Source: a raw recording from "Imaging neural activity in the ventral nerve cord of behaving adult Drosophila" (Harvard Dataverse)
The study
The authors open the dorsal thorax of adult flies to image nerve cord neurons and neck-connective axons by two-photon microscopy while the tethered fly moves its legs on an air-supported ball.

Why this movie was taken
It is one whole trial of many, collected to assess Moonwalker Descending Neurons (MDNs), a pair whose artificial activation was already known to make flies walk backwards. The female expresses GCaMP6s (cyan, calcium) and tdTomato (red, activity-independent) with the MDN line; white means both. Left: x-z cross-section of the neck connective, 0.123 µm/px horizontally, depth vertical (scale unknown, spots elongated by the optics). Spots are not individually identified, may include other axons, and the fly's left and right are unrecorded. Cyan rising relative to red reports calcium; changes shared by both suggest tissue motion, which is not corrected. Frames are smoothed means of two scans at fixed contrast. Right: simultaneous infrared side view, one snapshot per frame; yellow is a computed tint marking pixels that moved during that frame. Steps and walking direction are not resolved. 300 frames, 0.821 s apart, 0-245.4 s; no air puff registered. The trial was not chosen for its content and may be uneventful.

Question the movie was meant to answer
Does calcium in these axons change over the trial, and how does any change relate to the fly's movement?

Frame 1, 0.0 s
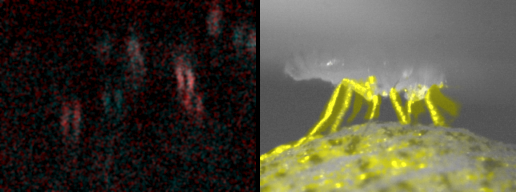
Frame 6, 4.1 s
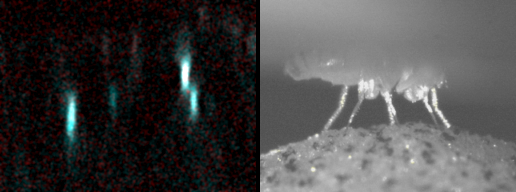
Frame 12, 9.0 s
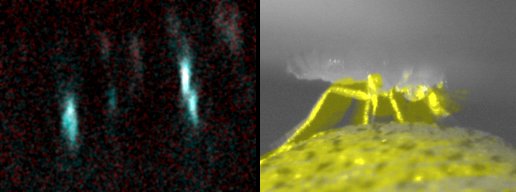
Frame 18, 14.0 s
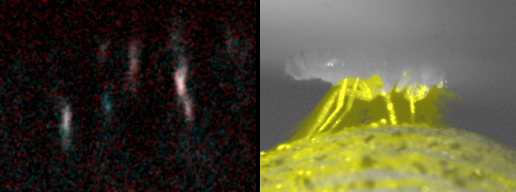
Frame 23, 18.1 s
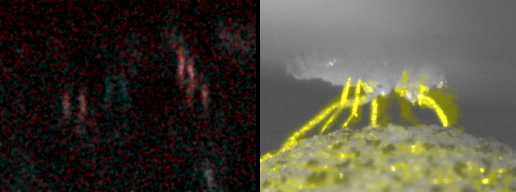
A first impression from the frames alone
High calcium carries over into vigorous movement after the first halt: a candidate reversal bout. Seen in frames and notes: the legs and ball move vigorously by 7.4 s, yet GCaMP6s still dominates at 9.0 and 9.8 s, with a clear fall only from 10.7 s. This is the trial's clearest overlap of strong calcium and vigorous ball motion. At 206.8 s movement starts from an already ebbed state and calcium falls further. Established: artificial MDN activation drives backward walking. Inference: the first seconds after 7.4 s may include backward walking or a turn, with spiking continuing into the bout. Slow indicator decay from a near-saturated level is the main alternative.

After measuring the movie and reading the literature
Calcium stays high as a fly restarts moving
In one fly, whenever movement restarted while calcium was high in nerve fibres labelled for "walk backward" neurons (6 of 6 restarts), calcium stayed up for about two seconds or more before falling, but the video cannot show whether the fly walked backward.

Two needed tests could not be run: ball direction over 7.4-10.7 s is not recoverable from one snapshot per frame, and there is no independent measure of how this indicator decays after a long plateau. The reversal reading is therefore undecided.

What is seen is clear. The fly halts for about five seconds while calcium climbs in both strong axon groups. At 7.4 s it moves vigorously again, yet the ratio holds (2.32 in the last still frame, then 2.39, 2.38, 2.34) before falling from 9.9 s. Unclipped pixels show the same plateau, so display clipping did not make it. Red changes are small beside the later green fall. Averaging two scans and smoothing cannot create a plateau several frames long, but the 0.82 s frame and one-frame synchronisation uncertainty could add about one frame of apparent carry-over. Depth smear and uncorrected motion add noise.

The pattern is general to this fly. Of 15 restarts in four trials, six began with clearly raised calcium, and in six of six the third moving frame kept more than a 5 s decay predicts. Allowing one frame of timing error, five of six still do. All six belong to one animal; the second fly offered no restart with high calcium. Delay to a 30% loss ranges from 2.5 to 5.7 s, which a single fixed decay does not give. Deconvolution also keeps drive up to about frame 12. But the decay constant is partly taken from this event, slower declines exist in the same trial, and carry-over at every high restart is also what a general indicator lag would produce. Continued activity is thus favoured, not proven. Frame 252, which falls at once, started low and is weak contrast.

For direction, only the step from frame 9 to 10 can be tracked. It is mainly yaw and roll, with a slight pitch in the backward sense if the head is to the right, dependent on an assumed sphere. The same yaw sign occurs at restarts 158 and 252. Later frames cannot be matched, and trail tests lean weakly backward without being decisive. A turn at onset is likely; what followed is unknown.

Calcium is higher at rest than in movement in this trial (1.13 vs 0.41), but in the other fly it is not (0.52 vs 0.62).

The source paper reports that MDN events precede brief backward walking on average and warns that decay obscures timing. The passages read do not describe carry-over from halts. What is left as new is a modest single-fly detail, on axons of unconfirmed identity, that the deposited optic-flow record could decide.

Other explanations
1. Slow, rounded indicator decay from a high level with spiking ending at or before onset: about 0.3. For: the ratio was already levelling at rest (2.07, 2.16, 2.32), carry-over occurs at all 6 high restarts, which is what a general indicator lag would give, and imaging-video synchronisation is only good to about one frame. Against: a one-frame shift leaves 5 of 6 above a 5 s decay, delays vary, and higher ratios exist. Frame 252 falling at once is weak evidence, since it started low.
2. A backward-walking bout in the first 2-3 s: about 0.12, untested beyond the first frame step. For: near the legs the ball moved +2 px towards the presumed head side from frame 9 to 10, with fitted pitch -0.015 to -0.029 rad on five assumed circles; tint-trail score leans rightward, 0.29 vs 0.23. Against: yaw (-0.07 to -0.08 rad) and roll (+0.034 to +0.051) are larger, pitch depends on the assumed sphere, null scores reach 0.19, and yaw has the same sign at restarts 158 and 252, where calcium was low to moderate.
3. Display clipping or tissue motion alone: about 0.03.

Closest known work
Nearest: PMC6197219 (opened, passages) - same data and line; events precede brief backward walking on average. What is left as new is only the carry-over of a halt-time plateau into restart, in one fly.
PMC9605690 (opened, passages): about 60% of descending neurons encode walking, very few resting; backward walking scarce and brief, so not analysed. Differs: population, not MDN line.
PMC7710706 (opened, passages): MDN targets under artificial activation; no natural MDN recordings in the passages read.
PMC13001486 (opened, passages): MDNs fire synchronously through gap junctions; agrees with the left-right agreement here, but one MDN is stimulated rather than recorded in behaviour.
PMC11446846: search abstract only, not opened; halting circuits, a lead.

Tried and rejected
Patch matching of ball texture: works at rest (0,0 shift, r about 0.98) and for frame 9 to 10, fails from 10 to 11 onward. Tint-trail correlation, flat and on a rotating sphere: clear signs at restarts 181 and 252, ambiguous at frame 10. Sphere fits: pitch sign at trial 1315 frame 152 changes with the assumed circle, and at 158 with bootstrap, so small pitch is not trustworthy. Clipping, red change, exponential decay and a one-frame shift were tested as explanations.
Against a general rest-active account: in the second fly the median ratio is lower at rest (0.52, 20 frames) than in movement (0.62), and in trial 1300 the difference is small (0.79 vs 0.66).

